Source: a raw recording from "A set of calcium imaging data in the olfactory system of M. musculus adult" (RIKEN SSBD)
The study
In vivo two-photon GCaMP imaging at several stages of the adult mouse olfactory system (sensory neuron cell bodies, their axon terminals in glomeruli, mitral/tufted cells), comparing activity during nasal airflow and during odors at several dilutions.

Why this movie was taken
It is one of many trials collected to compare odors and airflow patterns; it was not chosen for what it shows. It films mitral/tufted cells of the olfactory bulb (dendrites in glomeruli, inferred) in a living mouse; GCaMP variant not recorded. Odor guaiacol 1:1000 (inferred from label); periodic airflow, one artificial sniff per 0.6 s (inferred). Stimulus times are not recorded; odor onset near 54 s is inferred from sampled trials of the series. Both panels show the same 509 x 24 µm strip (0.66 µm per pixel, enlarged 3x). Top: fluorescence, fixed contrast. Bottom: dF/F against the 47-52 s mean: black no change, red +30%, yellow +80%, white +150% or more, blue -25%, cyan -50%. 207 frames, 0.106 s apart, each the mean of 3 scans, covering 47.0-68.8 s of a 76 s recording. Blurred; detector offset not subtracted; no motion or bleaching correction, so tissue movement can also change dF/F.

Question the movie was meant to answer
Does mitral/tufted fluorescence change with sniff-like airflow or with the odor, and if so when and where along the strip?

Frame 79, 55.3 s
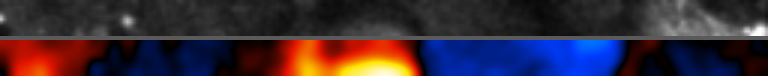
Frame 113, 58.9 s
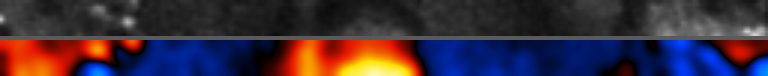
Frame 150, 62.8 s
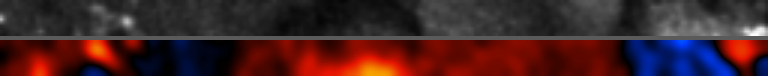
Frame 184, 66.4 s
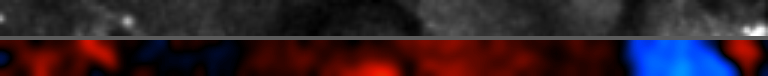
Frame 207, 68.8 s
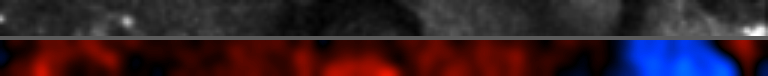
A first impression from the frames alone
The neuropil's long calcium loss follows its fine structure and is paired with brightening of the hollow, so part of it may be a local tissue or focus shift. Seen: through 55.7 s the vertical and diagonal processes are still crisp in raw fluorescence. By 57.6 s they have nearly vanished. The dF/F loss forms stripes along those processes, while the neighbouring dark hollow rises and a small pocket beside the bright corner falls. This opposite-signed pattern persists to the end and does not track the odor offset near 60.6 s. The processes faintly reappear from about 65.6 s. Inference: a drop in dendritic calcium would dim the processes but would not by itself fill the hollow, so a small local displacement, axial shift or odor-evoked vessel volume change could contribute. The notes relied on a steady bright spot at the far end of the strip, about 400 µm away, which cannot exclude local or non-rigid movement. This weakens the earlier reading of lost airflow drive. The much smaller sniff swing could also partly reflect different tissue entering the focal plane.

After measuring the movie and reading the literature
Fading fibres dimmed in place, probably lost calcium
In two guaiacol recordings of one patch of mouse olfactory bulb, fine fibres that had brightened with every artificial sniff dimmed without measurable sideways movement, most likely because they lost calcium activity, while a nearby dark patch brightened slowly for a reason that these films cannot settle.

Two tests the question needs could not be run: a calcium-insensitive marker and a z-stack. What follows therefore excludes sideways movement better than focus change.

Before odor, the right-hand neuropil swings strongly with each artificial sniff; its diagonal process goes from 60 at trough to 153 at peak. Under continuous airflow, without that swing, the same processes are faint before any odor. Their brightness depends largely on activity.

The reader correctly saw a loss that follows fine structure and a hollow that brightens during odor. But the vertical process keeps half its contrast at 57-58 s, bottoms at 64-65.5 s and partly returns. The opposite-signed pairing ends with the odor: afterwards hollow and neuropil fall together.

Lateral movement is not the cause. Registration that recovers imposed shifts, even in the dimmed images, finds at most 0.2 pixel in this neuropil. When gain, shift and blur are fitted together, the late loss is a drop to about a third with no shift. Contrary registrations exist in a wider window and in movie 64, at falling correlation.

The cause of dimming is inferred. Late loss maps correlate with the pre-odor sniff map at -0.97 to -0.98, beyond any of 99 synthetic shifts and blurs. But simple proportional dimming fits this movie equally well; only movie 64 favours the sniff map (0.79 vs 0.63). In the odor window itself, shift plus blur ties with sniff scaling, so a minor focus contribution there remains open. Repetition in movie 64, and unchanged process contrast in 2 of 2 acetophenone movies, argue against it.

Sniff swing falls equally in processes and surround; what differs is their mean. The adjacent glomerulus also loses swing during odor and regains it only partly, although its mean rebounds. Weaker airflow may therefore contribute. Adaptation or suppression of sensory input after odor excitation is the likeliest mechanism, published for related preparations, and untested here.

The hollow rises slowly in 4 of 4 guaiacol movies, including two in which the neuropil is above baseline during odor, so a net loss of neuropil signal is not required. It anticorrelates with neuropil during odor in all four, and rises abruptly in both acetophenone movies. Its source is unresolved. The 'pocket' is the bright corner body dipping in this movie only.

The striped split within one glomerulus, in two movies of one field, is the remainder worth a second look. The probable source paper could not be read.

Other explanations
1. Lateral shift: under 5% as main cause. At most 0.2 px in the neuropil window, verified with controls. Contrary readings: a wider window (185-245) returned dy up to +1.2 px in 63 after 61 s, and movie 64 returned up to -1.4/-1.0 px, both at falling correlation (0.68-0.94) while regional brightness changed. Dark-band edges move up to about 0.4 px in 63 and 0.5 px in 64; the vertical ridge centroid moves -0.6 px, towards where a faint ridge lies in continuous flow, 225.5-226.0.
2. Axial focus change as a minor part: about 20%. During odor it is not excluded: shift+blur without gain explains 0.50 at 58-60.3 s vs 0.53 for sniff scaling, and synthetic blur can reach r -0.68 against real -0.62 and -0.78. Against: it would have to repeat in 64 yet spare process contrast in acetophenone (about 40-45 and 31-34).
3. Weaker airflow delivery: about 10% contribution. Swing falls in both glomeruli in odor and recovers only partly. Against as sole cause: the neighbour's mean rebounds to 1.19 at 60.8 s while the vertical process is 0.63.
4. Bleaching or global gain: against; soma at x=42 stays within about 5%.
5. Hollow. Out-of-focus slow calcium, scatter from the bright corner, or vessel/tissue change are unresolved. Corner scatter is disfavoured in 63 (r -0.15) but possible in 64 and acetophenone (r 0.55-0.87). Vessel change untested.

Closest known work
Nearest opened: PMC8059884 (passages). Artificial inhalation, glutamate and calcium imaging in mitral/tufted glomeruli; adapting and suppressive responses, calcium suppression nearly always matched by glutamate suppression. Same: sniff-by-sniff decline during odor. Left as new: one process dimming more than its surround while air-driven swing falls equally in both, in 2 movies of one field.
PMC4585128 (passages): 30 s odor lowers later glomerular odor responses for minutes, attributed to peripheral adaptation. Same: outlasting loss. Differs: longer odor, wide-field, tested with odor not airflow.
PMC6597857 (passages): clean-air responses in 22/231 superficial tufted cells and 0/89 mitral cells; inhalation-linked suppression. Differs: post-odor loss of air drive not in the passages read.
PMC13116878 (passages): nasal airflow contributes to glomerular baseline. Differs: odor-induced loss not in the passages read.
PMC3578271 (not opened; search text only): juxtaglomerular cells code odor onset and offset.

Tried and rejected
Withdrawn after the final check: (a) that processes give up airflow drive before the surround; swing falls together. (b) That the hollow is independent: in all four guaiacol movies it is anticorrelated with neuropil during odor (-0.91 to -0.97) and after odor the sign varies (+0.78, -0.79, +0.59, +0.94); two slow ramps will correlate, so neither view is proved. (c) That the neighbour fully regains swing: only 0.55-0.65 mostly (0.43-0.66). (d) That the sniff-map fit alone proves lost drive in 63: proportional dimming fits equally.
Not used: raw correlation with sniff trough vs peak, 0.94 vs 0.95. Soma centroid moves up to -0.4 px in x during odor, also in acetophenone, next to an odor-changing spot; unexplained. Far-window (130-160) registration spoiled by the odor-activated dome. A hollow term from 61 barely helps 63 (0.95 to 0.97) but helps 64 (0.72-0.80 to 0.82-0.88).
Could processing make it? The fixed-contrast display clips bright pixels; light smoothing and 3-scan averaging hide motion faster than about 0.1 s and blur edges, but cannot create dimming that differs between odors. Whole-sniff-cycle windows give the same result. A single plane cannot exclude axial motion. Not possible: red channel, z-stack, next trial start.

